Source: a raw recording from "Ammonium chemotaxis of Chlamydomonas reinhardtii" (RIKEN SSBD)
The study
A Petri dish assay of ammonium chemotaxis in a swimming green alga. Wild-type strains, motility, phototaxis and ammonium-transport mutants and AGG1 transgenic lines were photographed over about 24 h. In the published protocol, 10^6 cells/ml lie about 2 mm deep in ammonium-free liquid in a 100 mm dish under even white light, with two 20 mm agarose blocks, one with 21 mM NH4Cl and one with none. The gradient develops by diffusion.

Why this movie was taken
It is one of two pf14 series, part of a comparison of motility mutants. pf14 (CC-613) has paralysed cilia lacking radial spokes. Left dish: blocks at left and right; which holds ammonium is not marked. Right dish: no blocks, a phototaxis assay under one-sided light (inferred from file names; direction unknown). Green is the algae's own pigment and reflects local cell density, through movement or growth; single cells are not resolved. Colour photos from above, about 240 µm/pixel (estimated). Frames 1, 2, 3, 5 and 9 are at 0, 2.8, 6.4, 11.9 and 24.6 h from setup; the others are black. Dishes were cropped, centred and rescaled, so small shifts remain; exposure, tint and glare vary.

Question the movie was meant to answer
Does the distribution of pf14 cells change over about 24 h in a dish with ammonium and control blocks, and if so, when and where?

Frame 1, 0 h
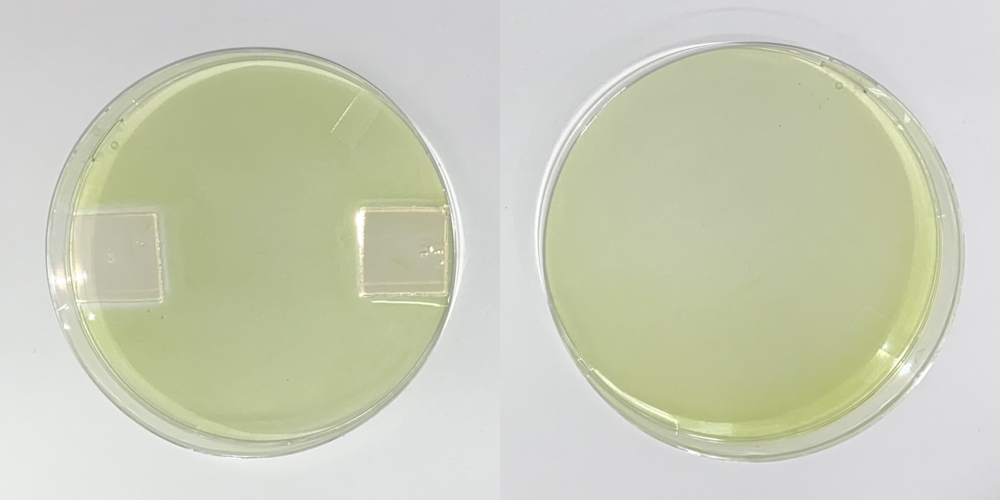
The dishes hold Chlamydomonas, a single-celled green alga that normally swims by beating two cilia. Dynein motors slide the axoneme's microtubule doublets, and radial spokes relay signals from the central pair that coordinate those motors. pf14 cells lack the spokes, so their cilia are paralysed, although the cells still carry chlorophyll and can presumably still sense and take up ammonium, a preferred nitrogen source. Any response that requires swimming should therefore fail.

Ammonium from one block will spread by diffusion, only about 2 cm in a day in still liquid, so the gradient should stay steepest near its source. The mutant thus tests whether a redistribution needs active motility. Settling (cells denser than water probably reach the bottom within about an hour), convection or local growth could still move or build up pigment without swimming.

At the start, the cells in the block dish are spread almost evenly: pigment is similar between the blocks and around them, with no convincing halo or cleared zone at either, and the agarose carries almost no pigment beyond a faint streak on each block. In the block-free dish, pigment looks deeper along the lower and right margin. With paralysed cells at time zero, a deeper liquid layer or uneven lighting is likelier than phototaxis, so this is the baseline for later comparison.

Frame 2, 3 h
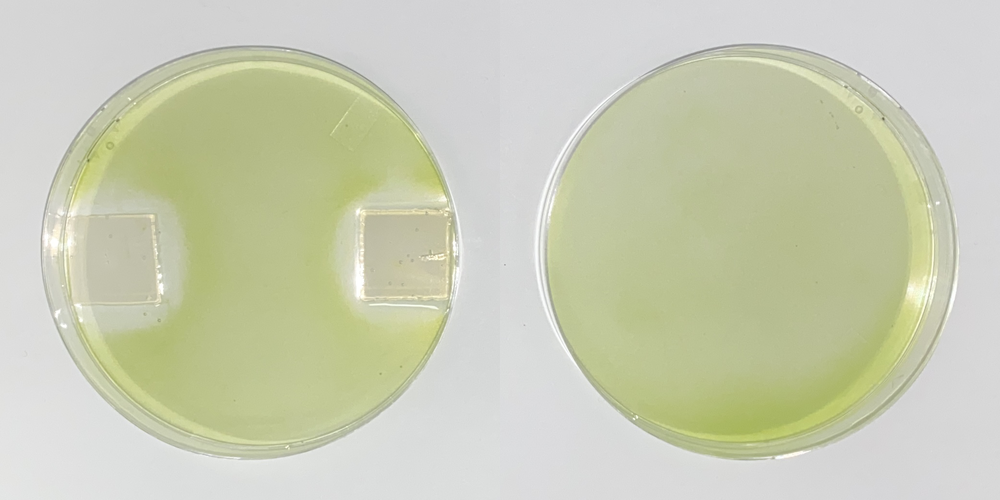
The pf14 cells have been cleared from around both blocks within about 3 h. A cell-free moat roughly 6-7 mm wide now surrounds each, and pigment is deeper in patches just outside it, so the cells were probably displaced rather than bleached. Because only one block holds ammonium, this similar clearing is not evidence of chemotaxis toward or away from it.

Swimming is not needed to explain it. The edge moved at about 0.6 µm/s on average, far below the roughly 100 µm/s of swimming wild-type cells, but random diffusion would shift cells this size only tens of micrometres. Slow flow is the likeliest carrier: perhaps liquid cooled by evaporation or made denser by solute sinks at the blocks and sweeps settled cells outward along the floor. The frames cannot confirm this, nor exclude residual motility.

In the block-free dish, cells have gathered in a denser band along the lower margin. This strengthening suggests real transport beyond the initial unevenness. Because phototaxis needs beating cilia, passive drift of settling cells, for example in a slightly tilted dish, is the likelier cause.

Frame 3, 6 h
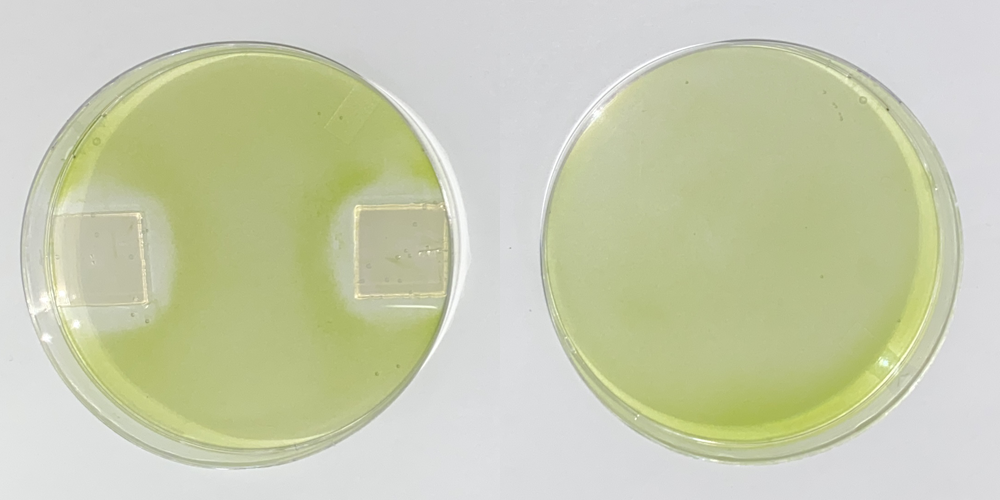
The pf14 cells have stopped retreating, but those around the right block are now gaining pigment faster than those around the left. This is the first departure from symmetry. Between 3 and 6 h the inner rim of the right moat deepened by nearly half and became a crescent, darkest at its upper shoulder. The left rim rose only about 13%, no more than the middle of the block-free dish, so a photo-wide tint or general greening could explain the left but not the right.

The right-hand gain came without visible loss elsewhere in the layer. Local pigment synthesis or growth therefore fits at least as well as gathering. In other work, nitrogen-starved Chlamydomonas given ammonium recovers quickly, with culture fresh weight up about 1.5-fold in 5 h (PMC4320484). If the right block is the source, its neighbours may be greening first; with the source unmarked this stays a guess.

Both moats keep the width they had at 3 h, about 6-7 mm. An edge following a fixed ammonium concentration outward by diffusion should have advanced roughly 1.5-fold, so this weakens a concentration-tracking retreat. It fits early flow that has faded, or one that still circulates but no longer carries cells past a balance point.

Paralysed-cilia mutants can still glide on surfaces at about 1.5 µm/s, driven by intraflagellar transport (PMC3679542), though coordinated outward gliding from both blocks seems unlikely. In the block-free dish, cells remain concentrated along the lower margin without clear further gathering.

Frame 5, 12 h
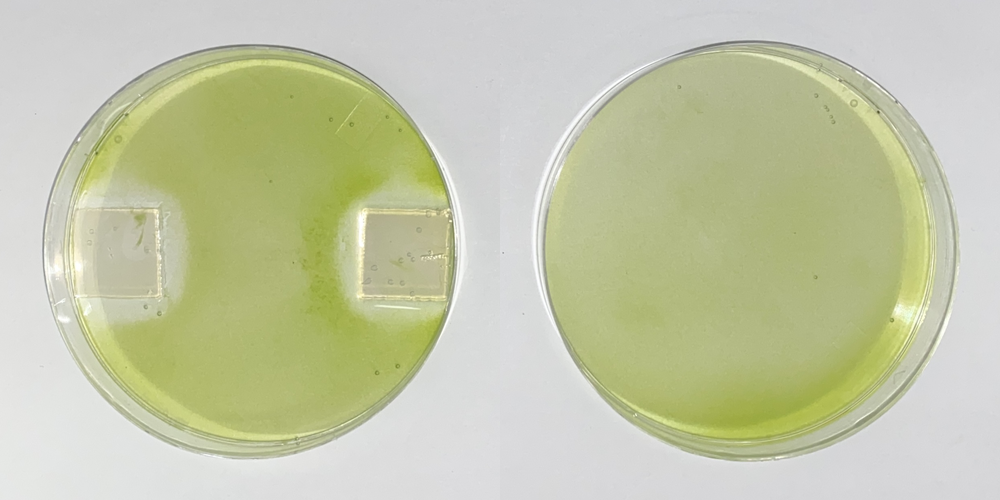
The pf14 layer near the right block keeps gaining pigment, and the excess now reaches beyond the rim. From 6 to 12 h the right inner rim deepened by about 40% and the sector above that block by about a third. The left rim and the centre rose only 11-13%, in step with the block-free dish. No part of the layer became clearly paler, so the right-hand excess looks like net production of pigment more than cells imported from the left. Growth or greening fed by ammonium from the right block would fit, but the source is unmarked and photographs cannot count cells.

Cells facing the inner side of the right block have also gathered into darker, grainy clumps, while the left rim stays smooth. Settled cells probably aggregate or adhere where they are crowded, or daughters stay together as they multiply. Local attraction is also possible, so clumping alone cannot be called chemotaxis.

Both moats stay about 6-7 mm wide, which again argues against cells tracking an advancing ammonium concentration and fits a flow balance or cells stuck to the floor.

Pigment has also deepened strongly in a small streak on the left block, and slightly in one on the right block, perhaps from trapped cells multiplying or collecting there. In the block-free dish, the band along the lower margin persists with little change.

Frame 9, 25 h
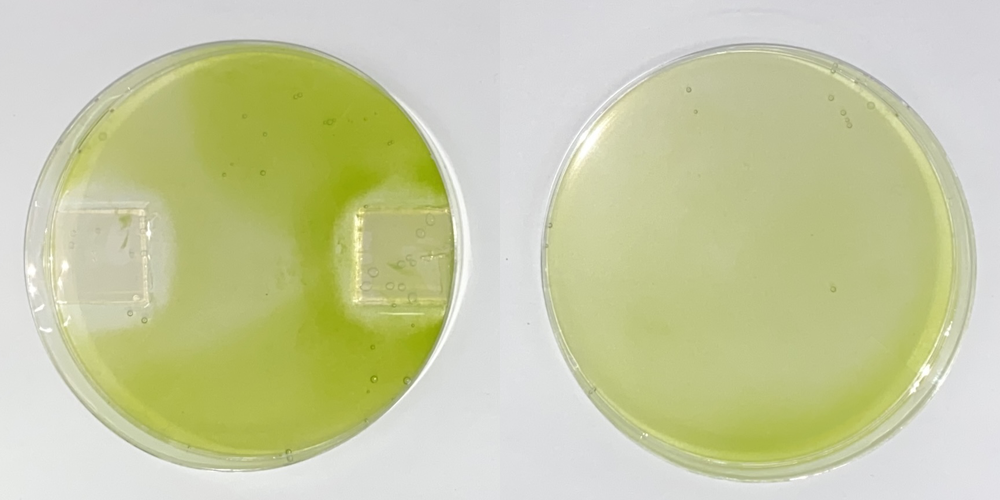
The pf14 cells now differ strongly between the two sides of the block dish, because the right gained pigment while the left merely stood still. Between 12 and 25 h the right rim deepened by about 40%, and apparent density about doubled at its upper shoulder and in the sectors above and below the right block; the lower sector reaches past the midline. The layer from the left block to the centre kept its 12 h density to within about 5%, so it looks pale by contrast and did not measurably empty or bleach.

This weakens drift or gliding of cells across from the left, which should have drained that side. Pigment averaged over the block dish rose by about half while the block-free dish did not rise, so net growth or greening near the right block is the best explanation. In other work, restoring ammonium to nitrogen-starved Chlamydomonas raised fresh weight about 2.5-fold in 24 h (PMC4320484), and paralysed pf18 cells, which can glide, showed no ammonium chemotaxis in a flow-free assay (PMC11621555). The right block is therefore probably the source, although nothing in the movie marks it.

The irregular, partly sharp boundary of the greened region is not what free diffusion alone would draw. Slow flow may have carried ammonium along the margins, or cells may have consumed it at an uptake front.

Both moats keep their width. The right one and its agarose have taken on some pigment, while the left pair stayed clear. The right rim now looks smoother, with only a faint grainy patch beside it. The block-free dish keeps its lower band without a comparable split, so the greening is block-related. It does not demonstrate chemotaxis.

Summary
Chlamydomonas normally swims with two beating cilia. pf14 cells lack the radial spokes that help control dynein, so their cilia are paralysed, and settling, flow, gliding or growth must account for most changes in pigment. At 0 h the cells were nearly even around both blocks. By 3 h they had been cleared from around both, leaving moats about 6-7 mm wide with denser patches just outside, probably through slow flow at the blocks. The moats then held their width, which argues against cells following an advancing ammonium concentration. From 6 h the layer around the right block gained pigment faster than the rest of the dish, first as a crescent at the rim. By 12 h that rim was clumped and the sector above was greener too. By 25 h the right rim and the sectors above and below it were far deeper. The layer from the left block to the centre did not lose pigment; it kept its 12 h density. Net growth or greening near the right block therefore explains the late pattern better than cells crossing from the left. In the block-free dish, the cells gathered along the lower margin by 3 h and changed little afterwards.

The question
Yes, the pf14 distribution changes, in two phases. Cells clear similarly around both blocks between 0 and 3 h (frames 1 and 2), and the moats persist to the end. A left-right difference is then already visible at the right rim by 6 h (frame 3), grows and clumps by 12 h (frame 5) and becomes strong by 25 h (frame 9). Its course between 12 and 25 h was not seen. The late difference is a gain on the right without loss on the left, as expected if the right block feeds the cells. All four other paralysed-mutant dishes of this dataset (one pf14, three pf18) also green most strongly on the right, which supports a consistent source side there. The side is still unmarked, and apparent pigment in uncalibrated photos cannot separate cell number from chlorophyll per cell. The movie gives no evidence of chemotaxis; in a flow-free assay paralysed pf18 cells showed none (PMC11621555).

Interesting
1. The cells are excluded from a stable moat around both blocks, even while pigment deepens outside the right one. This could be a flow balance or a meniscus effect; I am confident of the moat, not its cause. Track inert beads of similar size and density, with blocks equilibrated in the same medium and the dish humidified.

2. The greened region at 25 h has irregular, partly sharp edges and extends past the midline in the lower sector. Free diffusion of ammonium alone would not predict this; flow carrying ammonium, or an uptake front, is plausible with moderate confidence. Swap the blocks, image every 10 minutes, map ammonium with a dye or electrode, and measure cell counts and chlorophyll per cell on each side, with a division inhibitor, dead cells and gliding-defective mutants as controls.

3. Faint pigment streaks lie on both blocks from 0 h. The left one strengthens sharply between 6 and 12 h and then holds, while the right one strengthens gradually to 25 h. Stranded cells may be growing or collecting there; confidence is low. Microscopy of the block surfaces, with a division inhibitor, would separate these.

